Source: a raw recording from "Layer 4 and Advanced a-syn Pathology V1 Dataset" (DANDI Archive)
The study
Alpha-synuclein preformed fibrils, which seed Lewy-like aggregates, were injected into mouse primary visual cortex (V1), and neuronal calcium was imaged there in vivo, in layer 4 at 3-6 months and in Thy1-jRGECO1a mice at 11-13 months after injection.

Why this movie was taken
It is one of many recordings in the collection, not chosen for what it shows, and may be uneventful. It shows live Thy1-jRGECO1a mouse 1181, V1, 13 months after injection; the file does not say whether fibrils or control were injected. The run is labelled DG, read as drifting gratings; stimulus times are not stored. Two-photon imaging of jRGECO1a, a red calcium indicator in excitatory neurons, brighter when they fire; it does not label aggregates. Left: fluorescence, fixed contrast. Right: same field, dF/F against each pixel's 30th percentile in this clip, 0% (black) to +16% (white); fine speckle is noise, embossed edges are tissue motion. The clip is 59.6 s, 150 frames, an excerpt of a longer run (10 Hz, 4 raw frames averaged per frame), rigidly aligned and smoothed in time and space, so brief events are blurred. Bleaching is not corrected. Spatial scale not recorded; the picture may be rotated or mirrored.

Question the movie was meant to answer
During a visual stimulation run, does fluorescence in this field change over time, and if so where, when and in how many places?

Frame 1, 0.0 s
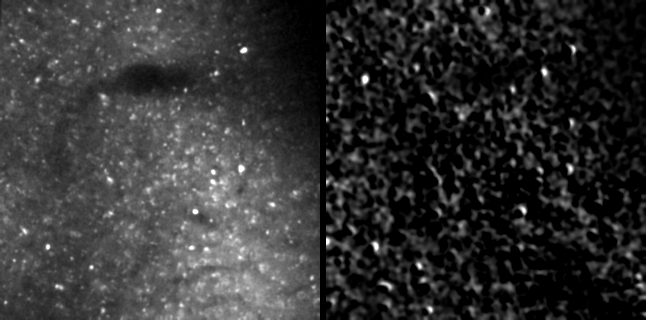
This is the visual cortex of an ageing mouse, where excitatory neurons carrying jRGECO1a turn firing into fluorescence: action potentials open voltage-gated calcium channels, calcium binds the indicator and it brightens, then dims as calcium is cleared, with a half-decay of about 0.11-0.18 s after visual responses in Thy1-jRGECO1a lines (PMC6181368). Drifting gratings normally drive V1 neurons selectively by orientation and direction, so responses should be scattered and intermittent. The run asks whether such activity appears here, 13 months after an injection that may or may not have contained fibrils; the indicator cannot show aggregates.

Fine-grained neuropil, the mesh of dendrites and axons, fills the tissue, but rounded profiles with dim centres also crowd the central and lower cortex. They are probably neuron cell bodies, since the transgene carries a nuclear export signal that leaves nuclei dark (PMC6181368). A blood vessel, unlabelled and light-absorbing, probably makes the elongated dark gap. The bright puncta may be indicator held in lysosomes, where it responds poorly to calcium (PMC4846379), or age-related lipofuscin or cut neurites; steady brightness alone is not firing.

The network shows no widespread activation: dF/F is mainly speckle, and several crescents at puncta fit slight tissue displacement. One thin, bent line, shown in the close-up, runs along an oblique pair of bright structures, so it is probably their displaced edge rather than a neurite filling with calcium.

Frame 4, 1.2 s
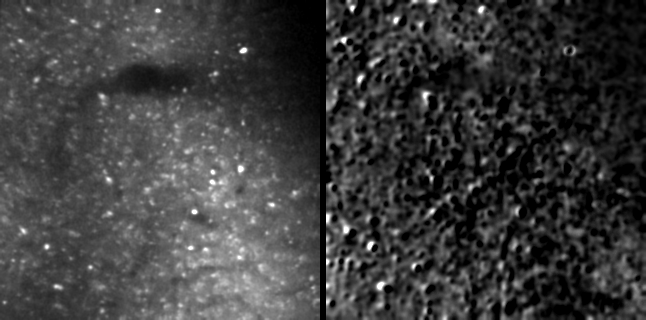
The cortex itself moves over this second, and that accounts for most of the change. Nearly all the bright puncta in the left and lower tissue now carry a bright edge on one side and a dark edge on the other, whereas at the start their crescents mostly lay on the opposite side. Neurites do not all gain calcium on the same flank, so this is a sideways shift of the tissue, probably from breathing, pulse or body movement. The puncta also smear sideways and lose about 15% of their peak brightness while keeping their total light, which fits rapid jitter within the averaged frames and could by itself leave a ring around an isolated punctum.

The bent line fades as the tissue shifts, and a new oblique streak near its former position has a parallel dark flank. Both fit displaced edges of bright structures, so neither shows calcium entry into a neurite.

The background rose by roughly 2% over most of the field, more in the left tissue and less in the centre. The vessel lumen, which holds no labelled neurons, brightened too, so smeared or field-wide light is as good an explanation as weak shared activity. No cell body clearly responds.

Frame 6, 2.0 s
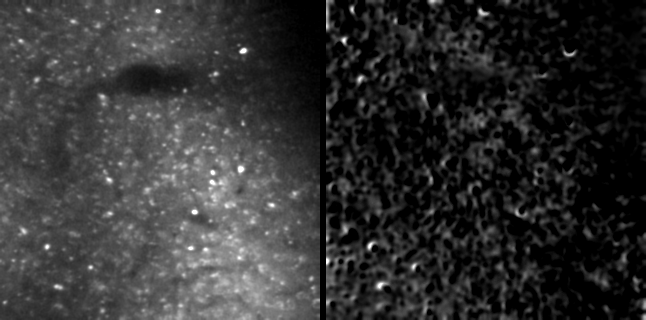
The neuropil's diffuse signal falls across the field, mainly from 1.2 s, and the tissue toward the lower side becomes darkest in dF/F. Calcium clearing from many fine dendrites and axons after weak shared activity could do this, but the vessel lumen darkens over the same interval, by more than the tissue around it. A change in light reaching or leaving the whole field, or light smeared in and out of the lumen, is therefore at least as likely.

Puncta in the left and lower cortex keep their bright edges on the same flank, now weaker, while the isolated punctum beyond the vessel trades its ring for a crescent on its lower edge. Sideways smearing peaks at 1.6 s, when puncta have lost about a fifth of their peak brightness but little of their total light, and it eases by 2.0 s. The tissue is therefore jittering quickly and unevenly, which rigid alignment cannot remove. The oblique streak faded along with its dark flank, strengthening the displacement reading.

A faint smooth patch persists in the neuropil around the vessel's end, too weak to call activity. No cell body or neurite shows a convincing calcium transient.

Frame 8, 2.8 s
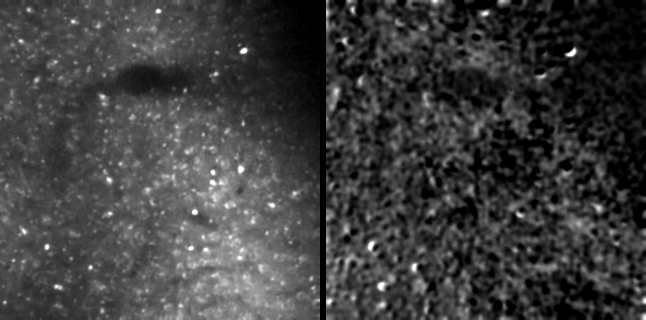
The neuropil brightens again across much of the cortex, reversing the dip within 0.8 s: the rise is slight by 2.4 s and broader by 2.8 s, about 3% in the left and lower side tissue but under 1% in the central tissue below the vessel. Shared calcium entry into many fine dendrites and axons could do this, as V1 neuropil often sums the input of many cells. However, the vessel lumen brightens by a similar 3%, and the dim tissue beyond it by about 2%; the dF/F view understates both because it damps dim areas. Light from above or below the imaged plane may reach the lumen, but a change in brightness over much of the field, from blood absorption or optics, is the simpler explanation. Without stimulus times it cannot be tied to a grating.

Movement has not stopped. Puncta in the lower left keep their bright edges on the same flank, and the crescent on the isolated punctum beyond the vessel thickens. A spot brightening beside another punctum is probably displacement too; a nearby diffuse patch in the neuropil, with no obvious punctum at its centre, is a weak candidate for local activity. No cell body responds.

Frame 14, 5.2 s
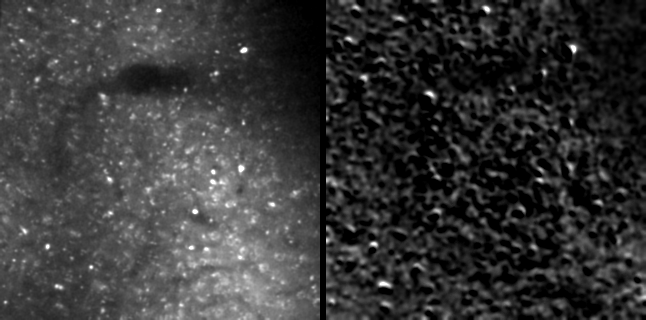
The neuropil loses its diffuse brightening as the cortex shifts again. The background peaks near 3.2 s, about 3% above the level at 2.0 s, then sinks gradually to a low level by 5.2 s. Calcium clearing after weak shared activity could contribute, but a decline of two seconds is slow for jRGECO1a after a single response, and the vessel lumen follows the same course. Dark edges also spread through the tissue as it falls, so displacement or a field-wide change in light is at least as likely. The diffuse neuropil patch noted earlier persists to about 4.0 s, then breaks up with the background, which leaves it unproven.

The movement also changes direction: puncta in the left and lower tissue turn their bright edges from the side toward the top, and the isolated punctum beyond the vessel goes from a lower crescent through a ring to an upper one. An oblique, neurite-like streak forms from 3.6 s, gains a dark flank and breaks up by 5.2 s, which again favours motion.

A punctum below the vessel's narrow end gains about 15% in total light around 3.2-4.0 s, more than its neighbours or a sideways shift explains, before flattening into a crescent. Calcium entry is possible; movement in depth of a small structure is a strong rival. No cell body responds.

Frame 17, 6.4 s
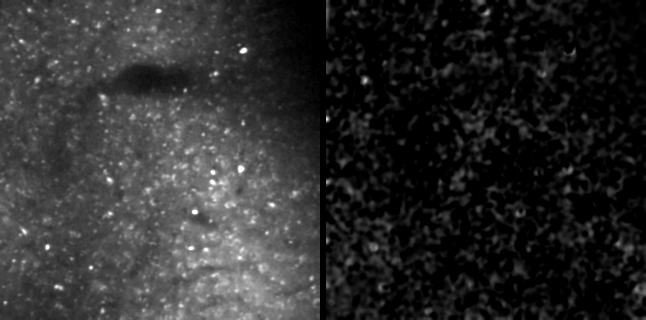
The cortex settles back toward its usual position, and most of the apparent activity disappears with the movement. At 5.6 s the displacement is still strong, with puncta below the vessel brightening on their upper side flank and darkening opposite. These crescents weaken by 6.0 s and are almost gone by 6.4 s, although the puncta themselves stay just as bright. That supports the earlier reading that they marked motion rather than calcium entry. Faint rings and partial rings remain at a few puncta, probably from a small residual shift or focus difference.

With motion low, this is the clearest view of the network so far, and it looks quiet: the neuropil is near baseline, with no responding cell body. A short oblique streak below the vessel's narrow end is gone by 6.4 s, again favouring displacement. A diffuse neuropil patch near the side edge dims without fully vanishing, and one punctum left of the vessel keeps a weak, compact glow. Either could reflect local calcium, but both are near the noise.

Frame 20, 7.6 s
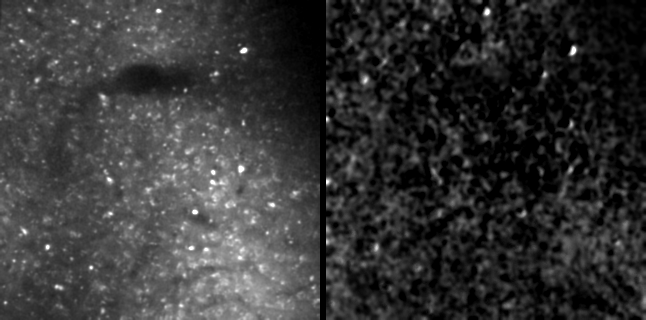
The neuropil brightens diffusely again, climbing steadily from 6.8 s to 7.6 s. The gain is clearest in the lower tissue toward the side edge and left of the vessel, while the central tissue below the vessel stays patchy and darker. Weak calcium entry shared by many dendrites and axons would give a gradual, uneven rise like this, and it begins while most puncta show little displacement, making simple sideways motion a poorer explanation than before. A focus change or altered blood absorption remains possible.

Focus is a real concern because the isolated punctum beyond the vessel changes from a lower crescent to a nearly filled bright spot, and a punctum near the upper edge brightens with it. The compact glow left of the vessel also persists and strengthens slightly, so it now looks less like a brief local transient. A faint patch along the vessel's upper border may be neuropil activity or movement of the vessel margin. No cell body clearly responds.

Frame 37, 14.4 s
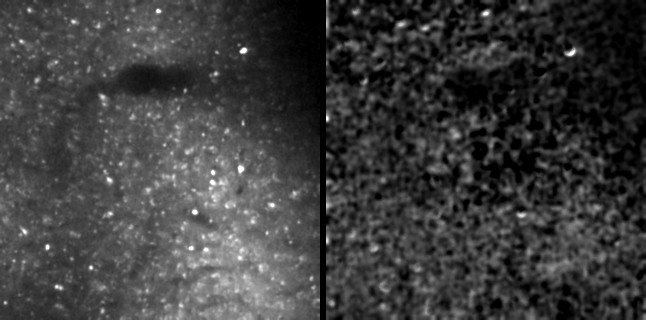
The neuropil stays raised to about 9.2 s, loses its diffuse brightening by 10.0 s, then brightens again by 14.4 s, more evenly than in earlier rises, across the left and lower tissue. The central neuropil below the vessel stays darker. Weak calcium entry shared by many dendrites and axons fits, particularly as most puncta have little edge contrast by then. However, the rise follows a large tissue shift, so a changed focal plane or blood absorption could explain it equally well.

In between, the cortex moves in several directions: puncta carry bright edges below at 10.0 s, to one side at 11.2 s, on top at 12.0 s and obliquely above at 13.2 s, when the embossing is strongest. The compact glow left of the vessel holds about 10-15% extra light until 12.0 s, whichever way the tissue has moved, and drops within a second of the strongest shift. A step down during movement, after a long plateau, fits a small structure leaving the focal plane better than calcium clearing or sideways displacement. A short oblique line, probably a neurite or a row of bright structures, reappears at 11.2-12.0 s where it lay at 7.6 s, but only amid this motion. No cell body responds.

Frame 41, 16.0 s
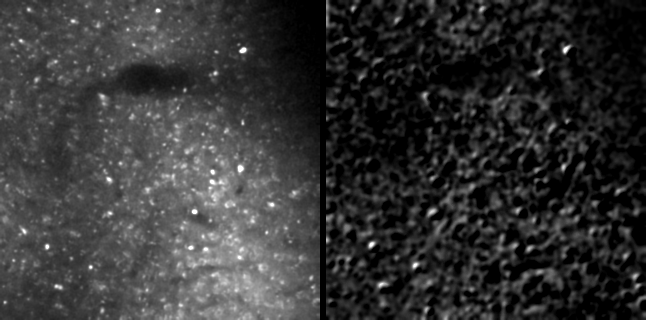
The neuropil loses its diffuse brightening as the cortex shifts again. Within 0.4 s the isolated punctum beyond the vessel swaps its lower crescent for an upper one. By 15.2 s puncta throughout the field have bright tops and dark undersides, and by 16.0 s the bright edges have turned obliquely to the upper side flank. This points to tissue displacement along a curved path, probably from body movement or breathing, rather than many neurites gaining calcium.

The background falls progressively from 15.2 s and its pattern partly reverses: the left tissue, bright at 14.4 s, becomes dark, while the neuropil just below the vessel is no longer the darkest area. Calcium clearance could contribute, but this redistribution during movement favours a changed focal plane, and weakens the case for shared activity at 14.4 s.

Oblique streaks emerge right of centre at 15.6–16.0 s, probably neurites, but their dark parallel flanks again indicate displacement. No cell body responds.

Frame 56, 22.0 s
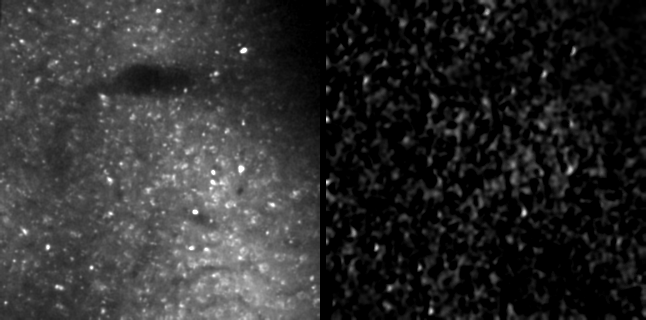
The cortex passes through a brief still phase and then shifts again, with no convincing neuronal response in either state. The crescents at puncta weaken after 16.0 s and are faintest at 19.2 s, when the neuropil looks quiet. By 20.0 s bright-and-dark edges return across the field, and a short oblique line reappears left of centre through 20.8 s. It lies beside an elongated structure that is bright throughout, so displacement explains it better than calcium entry into a neurite.

The neuropil brightens diffusely at 20.0–20.8 s, especially in the lower tissue, then falls there by 22.0 s. A patch below and beyond the vessel stays brighter than its surroundings. Local input to its dendrites or axons could do this, but the lower and central neuropil have traded places before during movement, so a tilting or changed focal plane is at least as likely. Two puncta in the central tissue remain bright on one flank, consistent with residual shift. No cell body responds.

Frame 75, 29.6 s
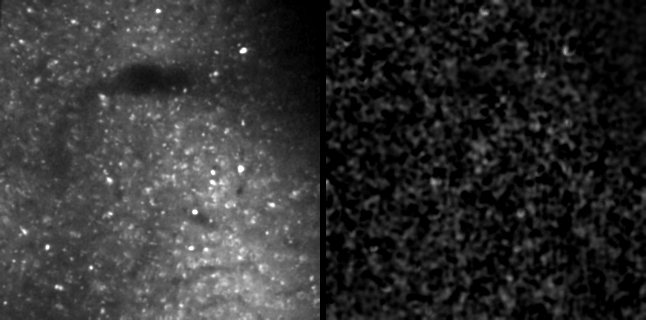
The cortex settles into smaller movements, and its neurons still show no convincing response. Bright flanks at the two central puncta shrink after 22.0 s; one is only a faint ring by 29.6 s, while both remain bright in raw fluorescence. The isolated punctum beyond the vessel goes from a strong side crescent at 23.2–24.4 s to a nearly filled spot at 27.2 s, then a lower crescent at 29.6 s. A calcium rise would more likely brighten it without moving from flank to flank, so small shifts and focus changes explain it better.

The neuropil brightens broadly at 27.2 s, darkens by 28.4 s, especially toward the lower side, and is faintly, evenly raised at 29.6 s. Weak shared input to many dendrites and axons is possible, but with no local focus, focus or blood absorption remains as likely. The patch beyond the vessel at 22.0 s is lost by 24.4 s, and a faint one at 25.6 s lies higher, so neither marks a sustained local response. No cell body responds.

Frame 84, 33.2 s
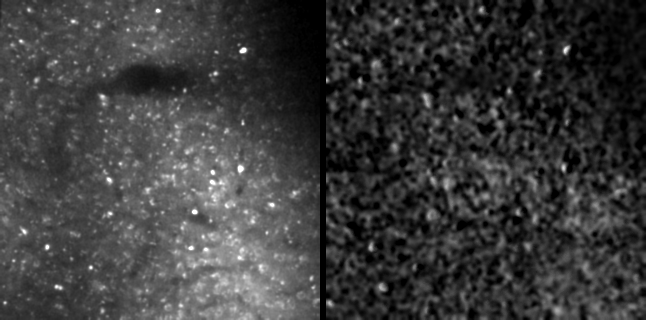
The neuropil brightens across much of the cortex, first centrally and then toward the lower side edge, in one of the clearer diffuse rises so far. After a weak rise in the lower corner at 30.4 s, the lower tissue darkens through 32.0 s while a faint central patch persists. The whole background then climbs by 32.8 s, and by 33.2 s a broad patch near the lower side edge joins it. Weak input shared by many dendrites and axons could build over about a second like this. Because central and lower tissue now brighten together, a simple focal tilt explains it less well than their earlier alternation.

The tissue shifts at the same time, though: two central puncta gain a bright flank on one side and a dark one opposite, and others in the left tissue form edges or partial rings. Focus or blood absorption therefore remains possible. The spot below the vessel's narrow end is also offset from its punctum, favouring displacement. No cell body responds.

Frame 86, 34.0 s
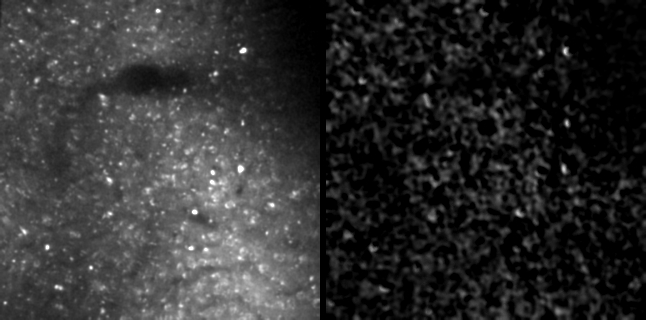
The neuropil loses its broad brightening within 0.8 s. It dims only slightly by 33.6 s, when the patch near the lower side edge is still visible, then falls steeply by 34.0 s. That patch disappears and the tissue toward that side becomes darkest, while a faint raised area remains in the central neuropil below the vessel. Calcium clearing from many dendrites and axons after weak shared input could be this fast. But the vessel lumen darkens by about 4% and the dim tissue beyond it by 3%, against 2% in the central neuropil. Unless light from above or below the imaged plane fills the lumen, this favours a field-wide change in light over calcium in local neurites.

The two larger puncta in the central tissue keep bright flanks on nearly the same side throughout, one turning slightly into a lower crescent. Sideways displacement thus changes little while the background drops, so it cannot by itself explain the fall. An axial focus shift or altered blood absorption still could, and the side-to-side unevenness resembles the earlier tilt-like changes.

A small punctum above these brightens steadily into a compact spot. Local calcium entry is possible, but its neighbours' edges make displacement likelier. No cell body responds.

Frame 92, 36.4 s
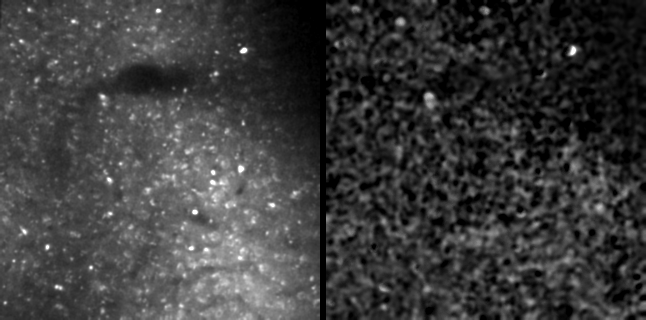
The neuropil brightens again, ending in one of the broader rises so far, after the cortex moves through a reversal. Through 34.8 s puncta carry strong lower crescents over a dark background; by 35.6 s the isolated punctum beyond the vessel has an upper crescent and the central puncta lose theirs. The small compact spot noted at 34.0 s disappears in the same reversal, supporting displacement over calcium entry.

A patch toward the lower side edge brightens at 35.2 s and weakens by 35.6 s. By 36.4 s the background is raised across most of the lower and central tissue while edges there are faint. Shared calcium entry into many dendrites and axons fits this, and sideways motion fits poorly. However, the vessel lumen has brightened at least as much as the tissue, which points to light changing across the whole field. Puncta near the upper edge, at the vessel's narrow end and beyond the vessel look nearly filled at once, but not for one reason: the one at the narrow end gains more than 10% in light, while the one beyond the vessel gains only a few percent and has mostly moved. A depth shift could brighten the first, so focus remains at least as likely as activity. No cell body responds.

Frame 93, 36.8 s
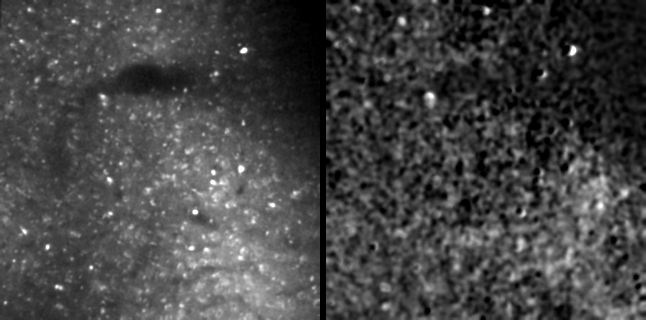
The neuropil brightens everywhere, reaching the largest field-wide rise so far, and most strongly toward the lower side edge. Over 0.4 s that side gains about 2.5%, the left tissue about 1.4% and the central tissue about 0.5%. Calcium entering many dendrites and axons that share input could produce the extra rise, and it overlaps the tissue that brightened at 33.2 and 35.2 s. Without stimulus times, that recurrence cannot be tied to gratings.

Two features weaken the case for calcium. The vessel lumen has risen by about 6% since 34.4 s, as much as the patch itself. Within the patch, puncta and other fine structure have brightened in the same proportion as the smooth background, as they would if the light over that tissue had increased. Indicator held in lysosomes responds poorly to calcium (PMC4846379), so stable puncta should lag behind active neurites. A local change in blood absorption, optics or focus could therefore explain the patch. The tissue also shifts slightly: central puncta now have bright flanks on one side and dark ones opposite. Two compact spots strengthen within the patch, but they lie on or beside steady bright puncta. No cell body responds.

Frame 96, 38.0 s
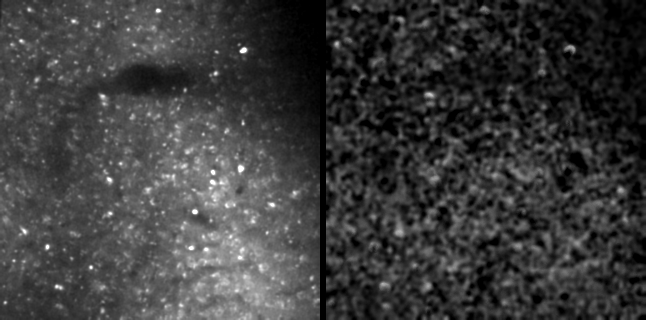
The neuropil passes its peak near 37.2 s and then dims across the whole field, losing its regional brightening within about 0.8 s. The patch toward the lower side edge is still clear at 37.2 s, reaching further into the lower corner, then drops sharply by 37.6 s and no longer stands out by 38.0 s, when the whole field is still raised by about 2%. The central neuropil dims more gently. Calcium clearing from many dendrites and axons after shared input could be this fast, but the vessel lumen falls with them, and fine structure in the patch loses the same fraction of its light as the background, as in a fall of light over the tissue.

The cortex also shifts slightly in this interval: crescents at the central puncta and beyond the vessel turn from the lower side flank at 36.8 s to the upper side at 37.2 s and the top by 37.6 s. The patch outlasts the first part of that turn, so sideways displacement alone explains it poorly. Dark blotches opening just above its former position by 38.0 s suggest a local focus or tissue shift. The patch is therefore an unproven response. Its innermost compact spot fades with it; the outer remains faintly. No cell body responds.

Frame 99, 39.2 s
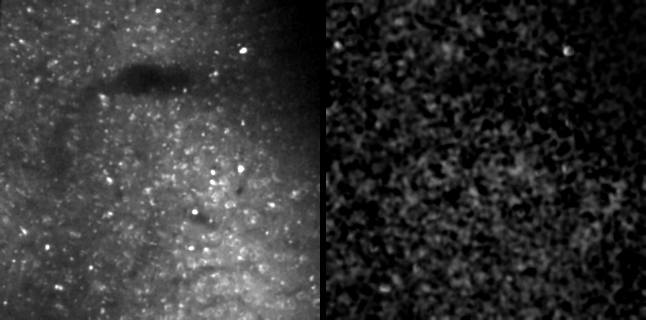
The neuropil continues to dim, now more slowly, as the cortex settles towards a low-motion state. The background sinks steadily through 39.2 s, most clearly beyond the vessel and along the lower side edge, and the vessel lumen sinks faster than the central tissue. Slow calcium clearance could contribute, but a fall shared with the lumen points to light changing over the field. A small focus change is possible too: the isolated punctum beyond the vessel goes from an upper crescent to a nearly filled spot by 38.8 s, while the crescent at the vessel's narrow end is lost.

The dark blotches noted at 38.0 s have largely filled in by 38.4 s, supporting their reading as a transient shift; the tissue toward the lower side edge looks smoother then, but it is no brighter. An oblique streak near the side edge at 38.8 s, possibly a neurite, breaks up by 39.2 s and remains unproven. A faint patch in the central neuropil persists as its surroundings dim. Sustained local input is possible, but the patch is near the noise. No cell body responds.

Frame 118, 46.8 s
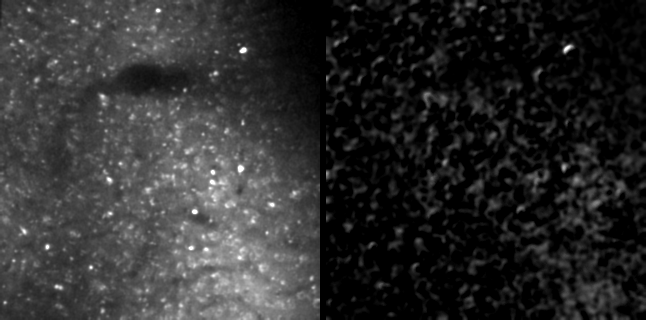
The neuropil toward the lower side edge brightens twice and begins a third rise. That tissue is dark through 42.4 s, forms a broad patch at 43.2-43.6 s, loses it by 44.4 s, regains it by 45.6 s on a faint wider rise, dips at 46.4 s and is returning at 46.8 s while the left and central neuropil look dark. Each rise is about 3-4%, against about 1% elsewhere, so the recurrence is real. Repeated shared input to local dendrites and axons could do this, roughly where the patch of 36.8 s lay.

Sideways shift alone explains it poorly: one central punctum keeps a similar bright side flank at 43.2 and 44.4 s while the patch vanishes, and the patch returns at 45.6 s with the isolated punctum beyond the vessel showing an upper crescent. Yet puncta and other fine structure inside the patch brighten by at least the same fraction as the smooth background. A calcium rise should leave stable, lysosome-like puncta behind, whereas a local change in light or focus would lift everything, and the latter now looks likelier. Without stimulus times the repeats cannot be tied to gratings. Lower crescents at 40.4-41.6 s mark displacement. No cell body responds.

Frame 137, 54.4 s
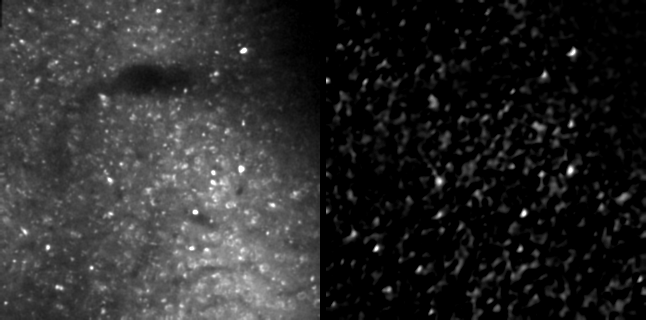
The neuropil toward the lower side edge brightens three times more, which makes this the most repeatable fluctuation in the clip so far. The rise under way at 46.8 s peaks at 47.2 s and shrinks to a remnant in the lower corner by 48.0 s; the patch returns strongly at 49.2 s, is dark through 50.4 and 52.0 s, reappears at 53.2 s on a wider rise, and is gone by 54.4 s. From 43.6 to 49.2 s the peaks are thus roughly 2 s apart. Dendrites and axons there could share recurring input, spontaneous or grating-driven, with calcium cleared in between. At 48.0 and 49.2 s the larger central punctum keeps a similar bright spot while the patch appears, so sideways shift alone explains it poorly.

However, at 47.2 and 49.2 s the fine structure in the patch brightens at least as much, in proportion, as the background, and the same tissue becomes the darkest at 50.4-52.0 s. Recurring changes in blood absorption, optics or focus fit that better than calcium confined to active neurites. At 53.2 s the fine structure rises less, so that event is less clear-cut.

The bright spots on puncta across the field at 54.4 s accompany a slight sideways and downward shift of the cortex, so they mark displacement rather than synchronous calcium entry. No cell body responds.

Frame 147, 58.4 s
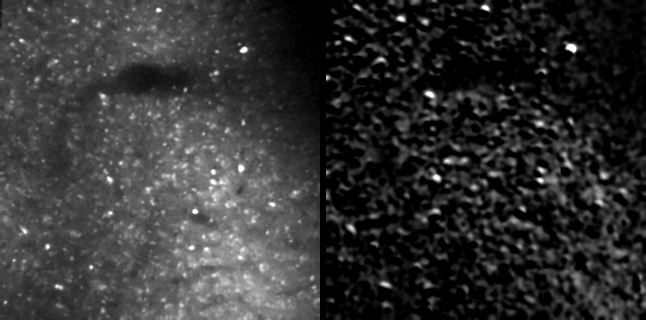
The neuropil is near its dimmest by 55.6 s, then brightens as a slow, spreading rise. At 56.4 s the gain, between 1 and 2%, is confined to central tissue below the vessel, with the tissue toward the side edge still dark. It spreads outward through 57.6 s and includes the lower side edge by 58.4 s. Shared calcium entry recruiting dendrites and axons over about two seconds could do this.

Rapid movement is a serious rival, because the rise begins as the puncta smear. They lose about a fifth of their peak brightness by 56.8 s while keeping their total light, and recover by 57.6 s, which fits jitter faster than the averaged frames more than a loss of focus. Light spread from puncta into the gaps between them can brighten the mesh and leave puncta dark or thinly rimmed, as they appear here. Smearing cannot by itself raise the average light of the tissue, so a tilting focal plane, blood absorption or weak activity must add something. A tilt would also explain the sideways advance, which weakens the case that the lower side edge is an independent active region.

By 58.4 s the cortex has shifted strongly, giving central puncta paired bright and dark flanks. No cell body responds.

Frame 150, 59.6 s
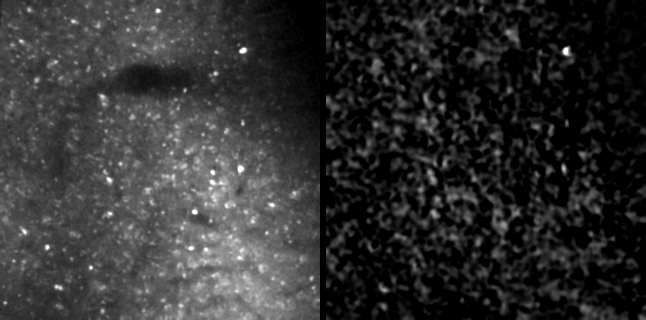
The neuropil brightens a little further toward the lower side edge at 58.8 s, evens out across the lower and central tissue at 59.2 s, then dims on that side by 59.6 s while the left tissue stays faintly raised. Calcium clearing from dendrites and axons after shared input could explain the fall. However, the cortex relaxes from its strong displacement over the same second: paired edges at the central puncta fade by 59.2 s, leaving a thin sliver on one flank of the larger punctum by 59.6 s. The handover from one side of the field to the other again resembles a tilting focal plane.

Over the clip, fluorescence does change repeatedly, as weak, diffuse rises of a few percent lasting about one to three seconds, with extra peaks toward the lower side edge. The vessel lumen follows most of the broad ones, and puncta follow most of the regional ones, so changes in light or focus explain them at least as well as activity. No cell body clearly responded, and once small shifts are allowed for, no compact spot in well-lit tissue exceeds about 15%. This cannot show that fibrils silenced these neurons, because treatment and stimulus times are unknown and only one plane was seen for a minute.

